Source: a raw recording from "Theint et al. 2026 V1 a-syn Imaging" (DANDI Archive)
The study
Lewy body dementias involve alpha-synuclein aggregates in cortical neurons and impaired visual perception. The authors inject primary visual cortex (V1) of Thy1-jRGECO1a mice with alpha-synuclein pre-formed fibrils, which seed aggregates, or a control solution, and image the awake mice through a cranial window over the following months.

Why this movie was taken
It is one of many recordings of spontaneous or visually evoked activity. Mouse 284, awake and head-fixed, is filmed in upper-layer V1 3 months after injection; the file does not say which injection it got. By protocol, gratings drifting in one of 8 directions were shown to the opposite eye for 1 s, with 3 s of gray between; onsets and directions are not in the file. Left: two-photon jRGECO1a fluorescence (brighter when neurons and their processes fire; it does not report aggregates). Right: same field, dF/F against each pixel's 30th percentile in this clip, smoothed, black 0% to white +73%; faint flickering grain is photon noise. The 59.6 s excerpt has 150 frames, about 0.4 s apart, each averaging 4 raw frames (10 Hz). Pixels are 1.1 µm. Frames were rigidly aligned; motion in depth and bleaching are uncorrected.

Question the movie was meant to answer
Which neurons and processes change in activity during grating presentation, when, and does this differ between fibril-injected and control mice?

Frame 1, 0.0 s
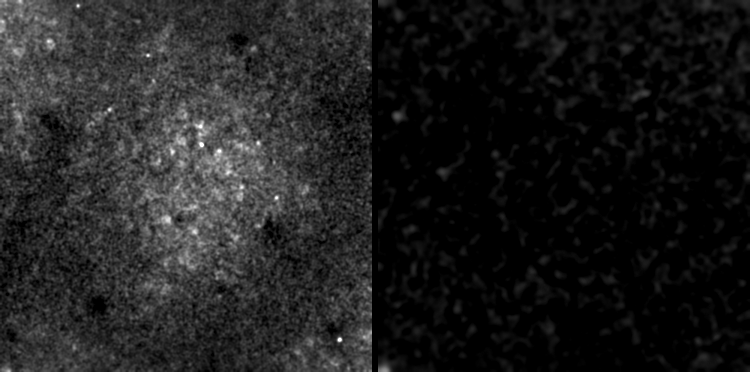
The recording shows the upper layers of primary visual cortex in an awake mouse, where pyramidal neurons and a dense felt of dendrites and axons process input from the opposite eye. When a neuron spikes or its synapses are strongly driven, calcium enters and binds jRGECO1a, which brightens quickly and fades over a few hundred milliseconds or more. In mouse V1, drifting gratings normally recruit scattered direction- and orientation-selective cells, while locomotion and arousal can raise activity across the whole network. The experiment asks whether seeded alpha-synuclein aggregates alter this recruitment; neither the aggregates nor this animal's treatment can be read from the signal.

At this moment the network is close to its resting level. Resting fluorescence comes mainly from diffuse neuropil, strongest in a central patch, with few clearly outlined cell bodies. The dark, rounded gaps are probably blood vessels, which lack the indicator. The small, sharp bright points could be processes, or indicator or autofluorescent pigment held in lysosomes; only their behaviour over time will tell. The dF/F map holds mostly weak grain, near photon noise, with slightly stronger spots at the left side and lower-left corner that may be local calcium signals. No coordinated population response is visible, and one frame cannot show whether a grating is on.

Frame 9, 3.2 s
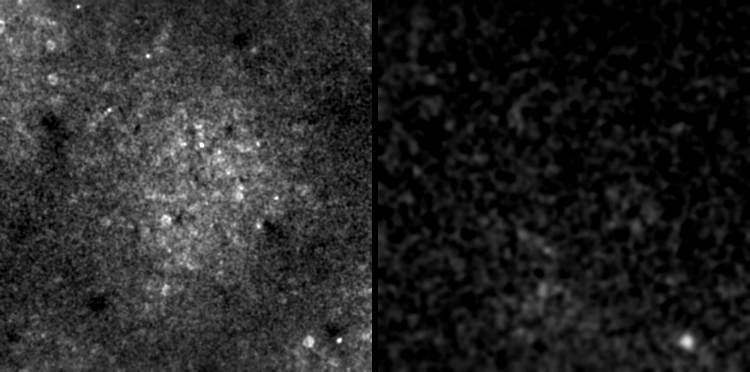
The network passes through a brief, roughly one-second bout of activity, then returns to near rest. By 0.4 s the neuropil has brightened broadly, and a few soma-sized spots flare: one strongly and one weakly in the central patch, plus a pair toward the upper left. At 1.2 s the neuropil is still raised but other cells lead, including an adjacent pair right of the patch's upper part, while the first strong cell has faded. By 1.6-2.0 s most of the signal is gone. This sparse, shifting recruitment over shared synaptic drive could be a grating response or an arousal-linked bout; without stimulus times neither can be favoured, and slight depth motion could add to the diffuse rise.

At 3.2 s one soma near the lower right fires almost alone over quiet neuropil, so single cells can be active without a network-wide rise. The sharp point beside it stays steady, as do several others, favouring lysosomal indicator or pigment over active processes.

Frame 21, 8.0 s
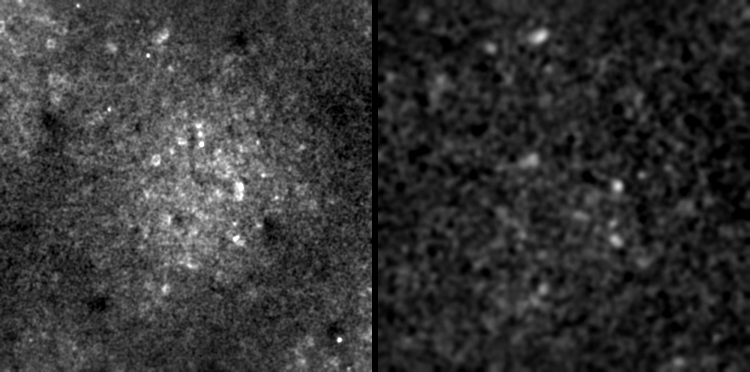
Neurons fire in two more sparse bouts, with one strong lone burst between them. At 4.0 s a soma below the central patch, rising since 3.2 s, peaks over modestly raised neuropil. The cell active at 3.2 s has faded while an immediate neighbour is bright. By 4.8 s the lead passes to one soma at the top of the patch, another in its lower part and others toward the edges. Nearly all are back near baseline at 5.6 s, so each cell's spiking was brief. At 6.8 s a soma at the upper left fires intensely and almost alone. At 7.6 s neuropil rises first in the lower half and the soma below the patch responds again, more weakly; by 8.0 s cells in the patch and near the top join.

Bouts at about 0.4-1.2, 4.0-4.8 and 7.6-8.0 s fit the 4 s stimulus cycle, and the changing membership would suit gratings of different directions. The return of one soma after about 4 s adds to this, though three bouts are few, and the burst at 6.8 s shows that strong firing also occurs between them. At 6.4 s the neuropil rises faintly with little somatic firing, perhaps subthreshold input.

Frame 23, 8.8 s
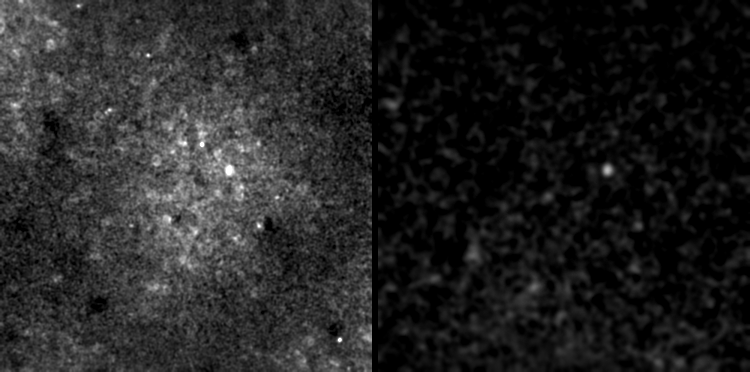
The third bout ends quickly, and the network falls quiet except for one cell at a time. By 8.4 s most neurons active at 8.0 s, including the pair near the top, have dropped close to baseline. One soma in the lower right of the central patch stays raised, then fades by 8.8 s. At 8.8 s a different soma, in the patch's upper right, brightens strongly, probably from a short burst of spikes. The neuropil around it is low, so this cell fires without detectable shared drive, as one did at 3.2 s.

The third bout raised neuropil by about 9%, as much as the second and for about as long, although fewer somata fired strongly. Shared input was therefore similar while spiking output was smaller, as a grating direction preferred by few of these cells could produce; spontaneous drive could do the same. The late single cell could be a delayed response or spontaneous. Neuropil returns toward baseline across the field, more in the upper part, most simply because synaptic input wanes.

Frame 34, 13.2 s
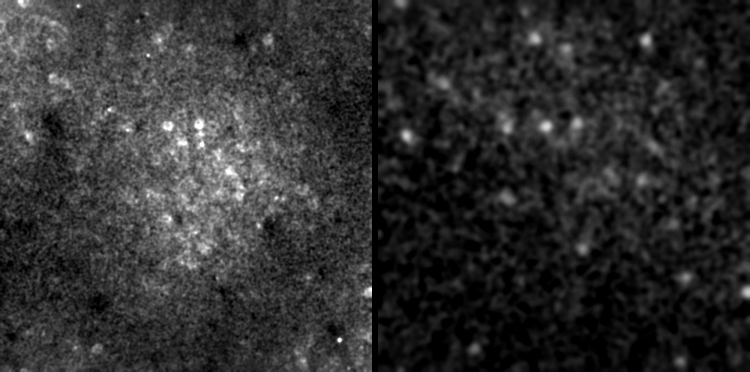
The network rests for about a second and a half, then neurons re-engage in two waves with largely different members. After the lone cell at 8.8 s falls silent, little happens until 11.2 s, when the soma below the patch and the lower-right cluster brighten together, as they did at 3.2-4.0 s. At 11.6 s a scattered group joins, including a cell in the upper central patch, one at the patch's left side and one at the left edge. Most have faded by 12.4 s, when a structure beside the vessel right of the patch leads. At 13.2 s a larger group fires: three somata in a row across the upper patch, others near the top and at both sides. Two show bright rims around darker centres, as expected for indicator kept out of the nucleus.

The 11.2-11.6 s wave continues the roughly 4 s spacing of the 4.0 and 7.6-8.0 s bouts and recalls the same soma below the patch, which strengthens the case for visual drive. The 13.2 s wave, with neuropil raised mainly in the upper half, comes 1.6 s later. It could be a response to the other edge of the stimulus, a delayed response or spontaneous activity.

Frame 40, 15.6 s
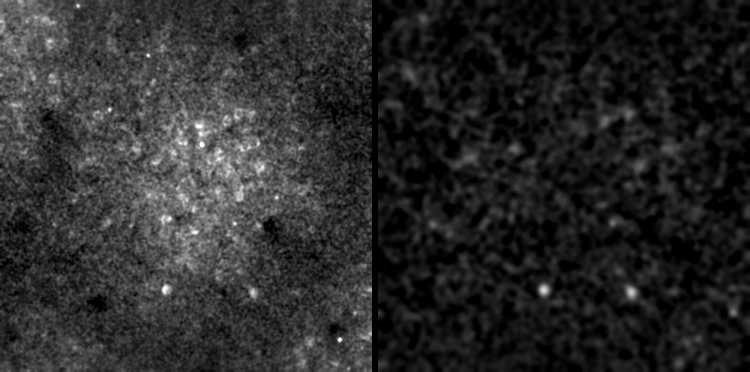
The network changes active cells within a fraction of a second, and some cells rejoin. Most of the group firing at 13.2 s has faded by 13.6 s while others lead, and by 14.0 s nearly all are quiet. One soma at the right edge outlasts them, staying bright through 14.8 s, probably because it kept spiking. The rightmost of the three upper-patch cells brightens again at 14.4 s. At 14.8 s a neuron in the patch's upper right, modestly active at 13.6 s, flares strongly, probably a spike burst, then falls by more than half within one frame. The indicator allows this: in other Thy1-jRGECO1a mice its signal halves within about 0.11-0.18 s after a visual response (PMC6181368).

Neuropil peaks at 15.2 s, about 13% above rest, with only weak somatic firing, suggesting mostly subthreshold input. At 15.6 s it falls while two somata below the patch, faintly raised before, fire together. One is the soma active at 4.0, 7.6 and 11.2-11.6 s, so it has now fired four times at roughly 4 s spacing. That favours a stimulus-locked response in this cell, while the firing between its responses may be later visual responses or spontaneous.

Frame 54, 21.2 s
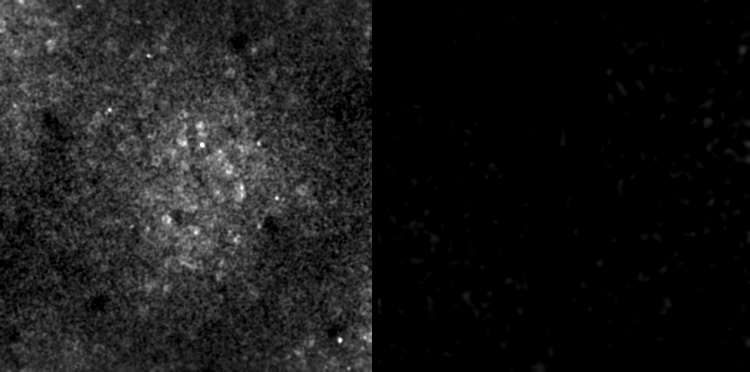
The network passes through sparse firing and a sharp paired response into its quietest state so far. By 16.4 s the pair active below the patch at 15.6 s has faded, while a soma near the top flares strongly and another at the patch's left side fires more weakly. Neuropil is raised mainly in the upper half, probably by shared input. Firing then thins to a few cells. At 19.2 s the left cell of the earlier pair fires again without its partner, and by 19.6 s the lower-right cluster flares even more strongly. Both stay bright at 20.0 s, then drop together by 20.4 s.

This is the fifth response at about 4 s spacing in the soma below the patch, and the cluster joined it at 3.2-4.0 and 11.2 s too. Recurrence over five cycles makes visual drive the better explanation for these cells, while the partner's silence shows that joint firing is not fixed. By 21.2 s the whole field lies about 7% below its resting level. Vessels and stable bright points hold their shape, so withdrawn synaptic drive or inhibition probably explains the trough better than a change of depth.

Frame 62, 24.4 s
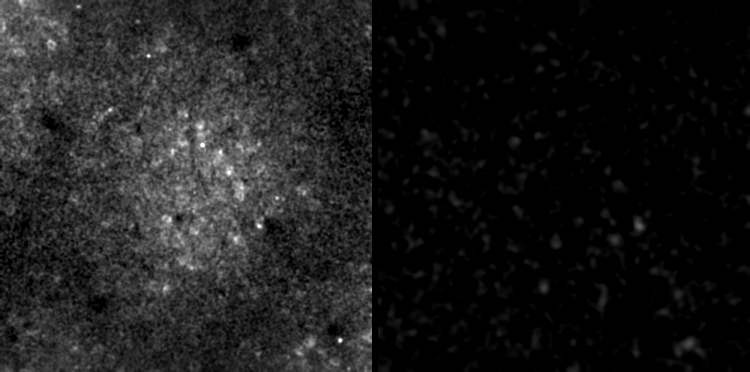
The network comes out of its trough into a bout that moves from isolated cells, through a broad rise in input, to strong firing in the lower field. At 21.6 s the field is back near baseline, and at 22.0 s a soma on the patch's right side fires almost alone. At 22.4 s a soma at the upper left flares, followed at 22.8 s by an intense one at the left edge. Neuropil rises broadly and peaks near 10% at 23.2 s while few patch cells fire, probably shared input that is mostly subthreshold. At 23.6 s the lower-right cluster flares strongly and the soma below the patch joins, with neuropil still raised, most in the lower half. By 24.0 s the neuropil has dropped while these cells and one in the patch's lower right remain bright; by 24.4 s they are nearly silent.

Somatic output thus follows the neuropil peak by about one frame, as expected if input builds before these cells reach threshold. The soma below the patch has now responded six times at about 4 s spacing, and the cluster was last strongly active at 19.6 s. Chance repetition is becoming unlikely, so these cells probably follow the stimulus.

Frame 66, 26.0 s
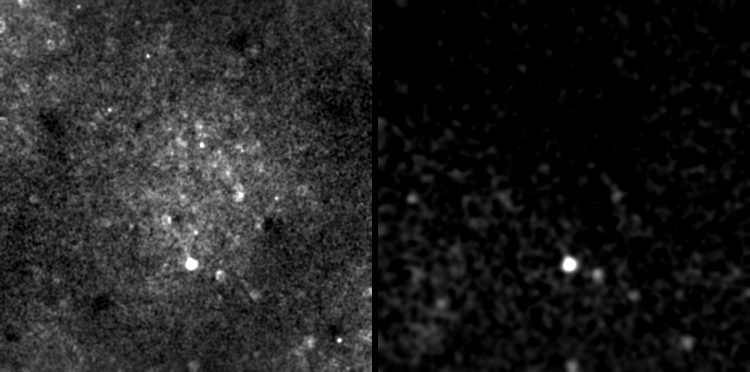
The network builds into one of its broadest bouts so far, then narrows to a single dominant neuron. At 24.8 s a soma on the patch's right side fires nearly alone. By 25.2 s it is still active and a mid-patch cell joins, but by 25.6 s a weakly active close neighbour has taken the lead from that cell. At 25.6 s many somata fire together: three in a diagonal row below the patch, the lower-right cluster again, and others at the left. Neuropil rises with them, mostly in the lower half, so here somatic output and probable shared input coincide.

By 26.0 s most cells fade, yet the first soma of the row brightens further, probably through sustained spiking. A faint thin process extends from it toward the patch in both frames, perhaps a dendrite filled with calcium by back-propagating spikes. Upper-field neuropil dims at once without visible displacement of vessels or bright points, so input there probably stops. The bout comes 2 s after the lower-right cluster's response at 23.6 s. It could be a response to the other edge of the grating, a delayed response or a spontaneous bout.

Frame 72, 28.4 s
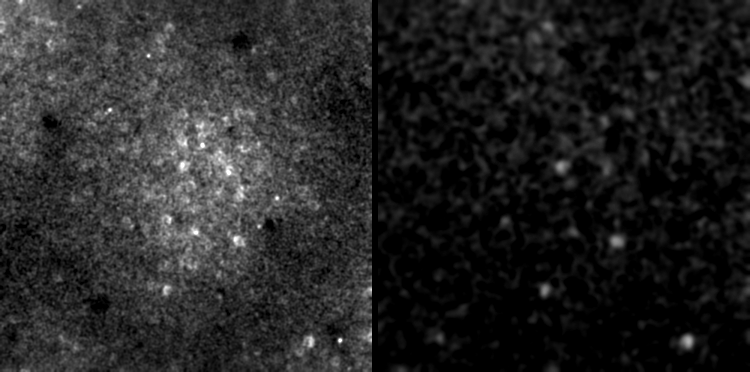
The network drops into a trough, then recruits a new set of cells in one of its broadest bouts. The strongly firing neuron below the patch is still more than half bright at 26.4 s and near baseline at 26.8 s, probably as its spiking tapers, while almost the whole field dims. At 27.2 s the lower-right cluster leads as neuropil rises, most in the lower half, and cells at the patch's left edge and below the patch begin to brighten. By 27.6 s these fire clearly, the cell below the patch most strongly, and neuropil reaches about 13%. It and the left-edge cell stay bright at 28.0 s, suggesting sustained spiking under shared input. By 28.4 s neuropil has fallen and only a few somata remain raised.

This is the seventh response at about 4 s spacing in that cell below the patch, so the bout probably follows the stimulus. The bout at 25.6 s, 2 s earlier, falls between these beats and recruited the diagonal row instead. Both cannot be onset responses: one may follow grating onset and the other its end, or the mid-cycle bout may be spontaneous. The lower-right cluster joined both, so it can respond at two points of the cycle.

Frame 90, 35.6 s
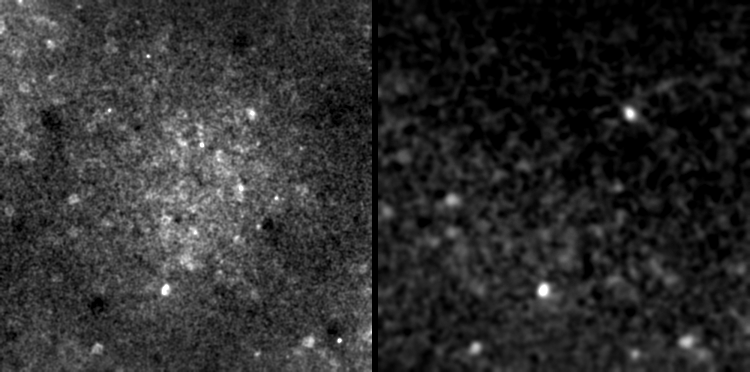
The network keeps recruiting small groups for about six seconds, then the lower field responds again as a unit. From 28.8 to 30.0 s a soma on the patch's right side stays bright, probably spiking throughout, joined by a neighbour and by a right-edge cell; two upper-patch cells follow at 30.0-30.4 s. Neuropil rises again at 30.8 s with modest firing, probably subthreshold input. The soma below the patch responds moderately at 31.2-32.0 s. At 32.4-32.8 s the right-side soma fires strongly again with a cell at the lower right, and the right-edge cell returns at 34.0 s.

At 35.2 s the lower-right cluster flares first, with the soma below the patch; by 35.6 s the cluster is fading while that soma and one at the patch's upper right fire strongly. Neuropil is raised only in the lower half, so this part of the field receives its own drive. The soma below the patch has now responded in nine successive 4 s cycles. This strongly favours a stimulus-locked cell that answers whatever the direction, perhaps driven by the change in the screen rather than by one orientation.

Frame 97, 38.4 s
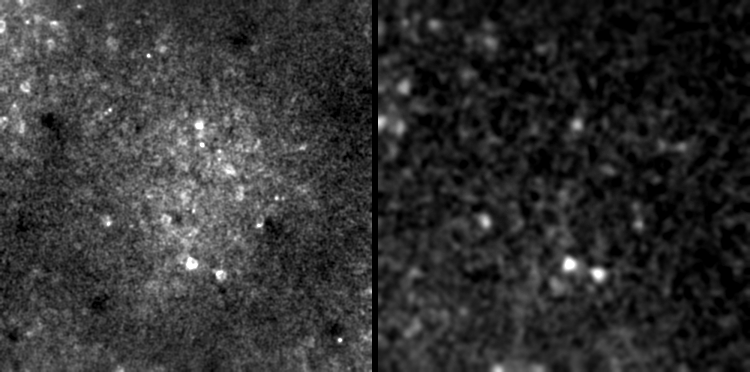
The network falls into a lull of about a second and a half, then a partly familiar set of neurons fires abruptly. The soma below the patch and its partner at the upper right are only partly faded at 36.0 s and near baseline by 36.4 s, as expected when bursting stops. Neuropil, already low in the upper field at 35.6 s, is now about 3% below rest nearly everywhere, probably through weaker synaptic drive after the response.

At 37.2 s a soma at the patch's upper left flares while the field is still low. By 37.6 s a few cells are moderately active, including a mid-patch soma that fades from 38.0 s. At 38.4 s two neighbours at the patch's lower edge flare from near baseline within one frame, probably from near-simultaneous spike bursts. They are the first two cells of the diagonal row that fired at 25.6 s; the third stays silent. A cell left of the patch, weakly active at 36.8 s, an upper-patch soma and several left-edge cells join over raised neuropil, suggesting shared input. The row again fires between the responses of the cell below the patch, which is quiet. It may therefore answer another part of the stimulus cycle.

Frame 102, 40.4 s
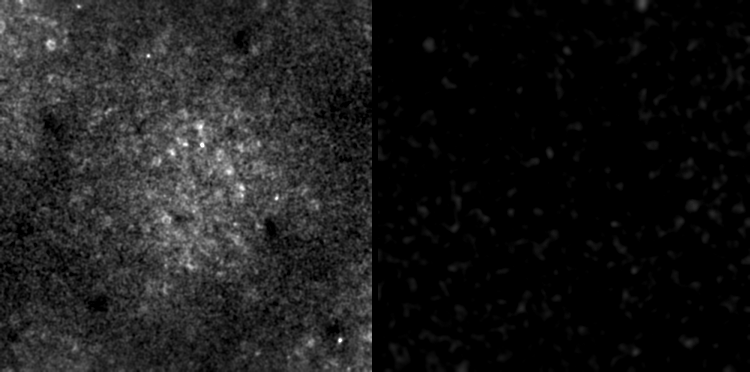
The network completes one bout, switches to another set of neurons and then dims abruptly. At 38.8 s the two neighbours at the patch's lower edge stay bright, the cell left of the patch strengthens, and a right-side patch soma and a structure beside the vessel flare. Neuropil falls meanwhile, so a small group probably spikes strongly despite weaker shared input. By 39.2 s the left cell and the left neighbour outlast the rest.

At 39.6 s neuropil rises again, mainly in the lower half, while a lower-left soma fires strongly. By 40.0 s this cell is fading and neuropil reaches about 11%, as others fire: the upper-patch soma again, the lower-right cluster, the soma below the patch and right-side patch cells. The cluster and the soma below the patch last fired at 35.2-35.6 s, so this second group keeps their 4 s rhythm, now for the tenth time in that soma, and is probably stimulus-locked. At 40.4 s nearly everything falls below baseline within one frame, as at 20.4, 24.4 and 36.0 s. A dip that follows the lower-field response this regularly suggests withdrawn drive or inhibition.

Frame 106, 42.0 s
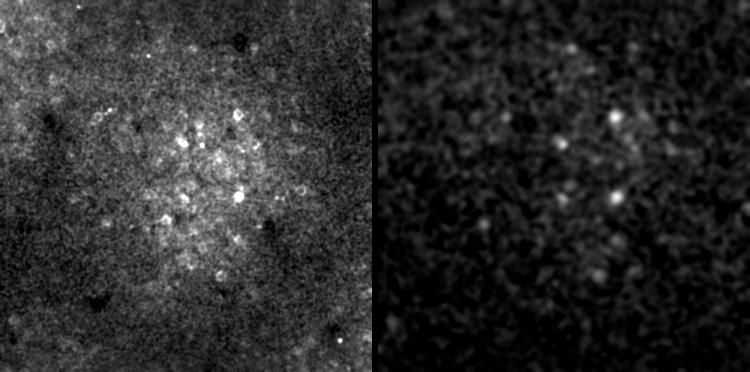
The network leaves its trough and starts a bout that lasts at least 1.2 s, with one neuron staying active while others change around it. At 40.8 s a soma at the patch's lower right fires strongly while most neuropil is still low. By 41.2 s it is fading, and a soma above it on the patch's right side leads, joined by a mid-patch cell and others to the upper left and right. Most of these weaken by 41.6 s as neuropil rises, mainly in the upper half, so spiking precedes the diffuse signal. At 42.0 s the right-side soma brightens again, probably from a second burst, while an upper-patch neighbour that had been rising since 41.2 s and another upper-patch cell flare.

The bout begins about a second after the lower-field response at 40.0 s and runs to 2 s after it. Bouts at 13.2, 25.6 and 29.2-30.0 s held a similar place after the responses at 11.6, 23.6 and 27.6 s. The upper and central cells may therefore answer a different part of the stimulus cycle from the lower field, each in only some cycles, as direction-selective neurons would; persistent spontaneous firing probably adds to it.

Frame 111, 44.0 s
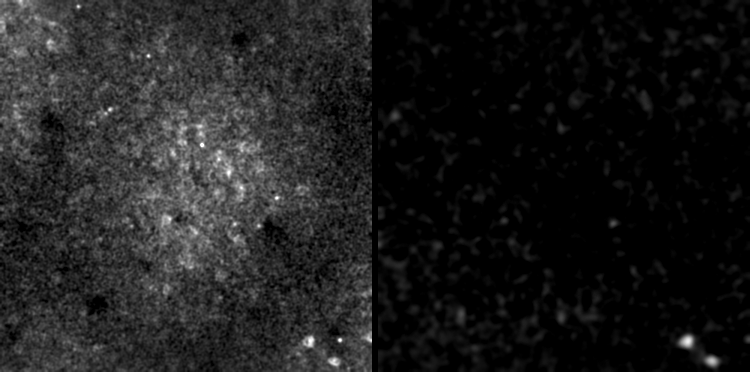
The network's bout in the central patch ends, and firing narrows to two neighbouring somata in the lower-right cluster. The right-side soma drops near baseline by 42.4 s, and the upper-patch cells weaken as a mid-patch cell and one to the right of the patch take over modestly. By 42.8 s only the latter and a soma at the upper-left edge stand out. At 43.2 s the lower-right pair begins to rise, one cell leading. By 43.6 s both are strongly active, with weaker cells below and left of the patch, over moderately raised neuropil.

At 44.0 s almost everything else falls to or below baseline while the pair stays bright. Because jRGECO1a fades within a fraction of a second, persistence for a whole frame suggests that they kept spiking. Joint firing could reflect shared input or similar tuning. The cluster has now responded in eight of eleven successive 4 s cycles and the soma below the patch in all eleven, so visual drive is well supported for both. The cluster's extra response at 25.6 s shows only that it can also fire between beats. The dip at 44.0 s again follows the lower-field response.

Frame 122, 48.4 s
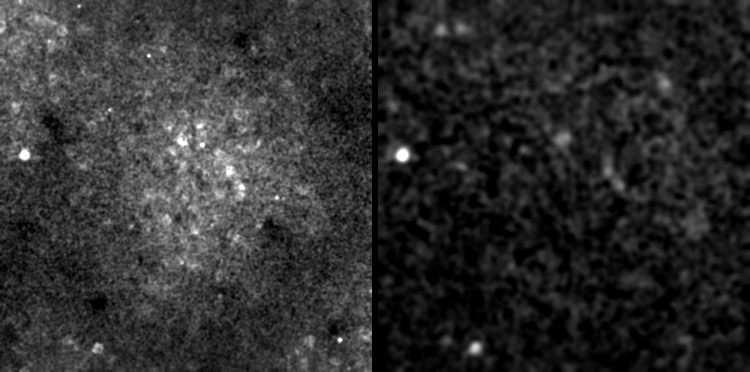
The network fires strongly in a small upper group, fades, skips an expected lower-field response, then re-engages with one neuron far brighter than the rest. By 44.8 s the lower-right pair is near baseline and a few cells stir, mainly in the upper half. At 45.2 s a soma at the patch's upper left and one on its right side flare strongly, with another in the lower patch, over neuropil raised mainly in the upper half. They weaken by 45.6 s, and by 46.4-46.8 s only modest firing remains while neuropil declines. At 47.6 s nearly everything is at or below baseline, although the soma below the patch and the lower-right cluster were due to respond. That soma rises only faintly at 48.0 s, its first weak cycle, perhaps because the direction shown was ineffective or the animal's state had changed.

At 48.4 s neuropil rises, mainly in the upper half, and a left-edge soma not evident at 47.6 s flares intensely, probably from a spike burst. A lower-left soma joins, and an upper-patch soma last active at 44.8-45.6 s returns. The upper field thus responds while the lower field is nearly silent, which suggests that the two receive partly separate drive.

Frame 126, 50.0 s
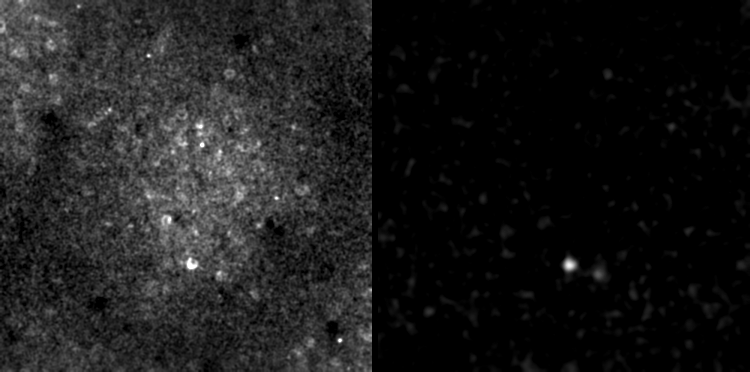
The network passes activity from group to group for over a second, then falls abruptly into a trough with only one neuron still strongly bright. By 48.8 s the intense left-edge soma is already fading while an upper-right cell peaks. At 49.2 s a soma near the top leads, joined by upper- and mid-patch cells and several at the left, over neuropil raised mainly in the upper half, probably shared input. By 49.6 s two neighbours below the patch flare from near baseline, with a weaker third cell in line: the diagonal row active at 25.6 s, whose first two cells also fired at 38.4 s. Its first member again outlasts its neighbours, suggesting repeated co-recruitment with unequal spiking.

The row fires 24 s, or six stimulus cycles, after 25.6 s and again between the beats kept by the lower field, so a response to one preferred grating at another point of the cycle is plausible. At 50.0 s most of the field drops about 5% below baseline while vessels and stable points keep their form, so reduced synaptic drive probably explains the fall. The persisting cell has probably kept spiking, since jRGECO1a alone would fade faster.

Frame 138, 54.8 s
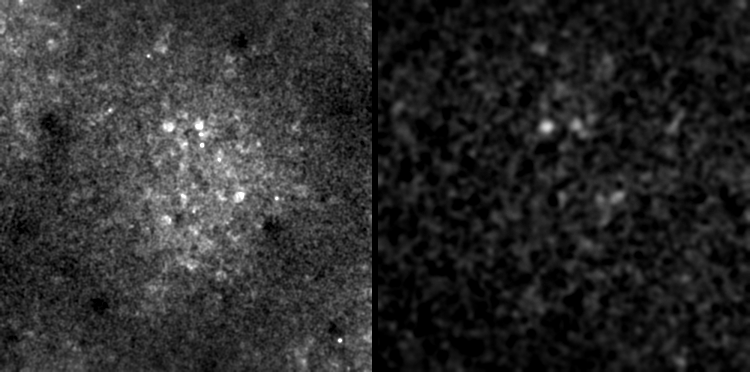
The network goes through about five seconds of mostly sparse, shifting activity, in which the lower-field rhythm returns and neurons that fired together earlier now fire apart. The cell still bright below the patch loses about a third of its signal per frame and is a weak remnant by 50.8 s. This is slower than the 0.11-0.18 s half-decay of jRGECO1a in other Thy1 mice (PMC6181368), so its spiking probably tapers off. At 51.2 s the soma farther below the patch fires strongly together with the left-edge soma, resuming its 4 s spacing after the weak cycle near 47.6 s; both are fading at 51.6 s as the field dips. By 52.4 s two upper-patch neighbours, a lower-right patch cell and one at the upper-left corner are active.

The diagonal row's second member leads at 53.2-53.6 s, and its first responds modestly at 53.6-54.0 s. Co-recruitment in the row is therefore conditional, probably reflecting partly shared input rather than fixed coupling. At 54.8 s neuropil rises broadly as two upper-patch somata take the lead and a right-side soma active at 53.2 s returns. Broad drive with new leaders suits either a grating or arousal.

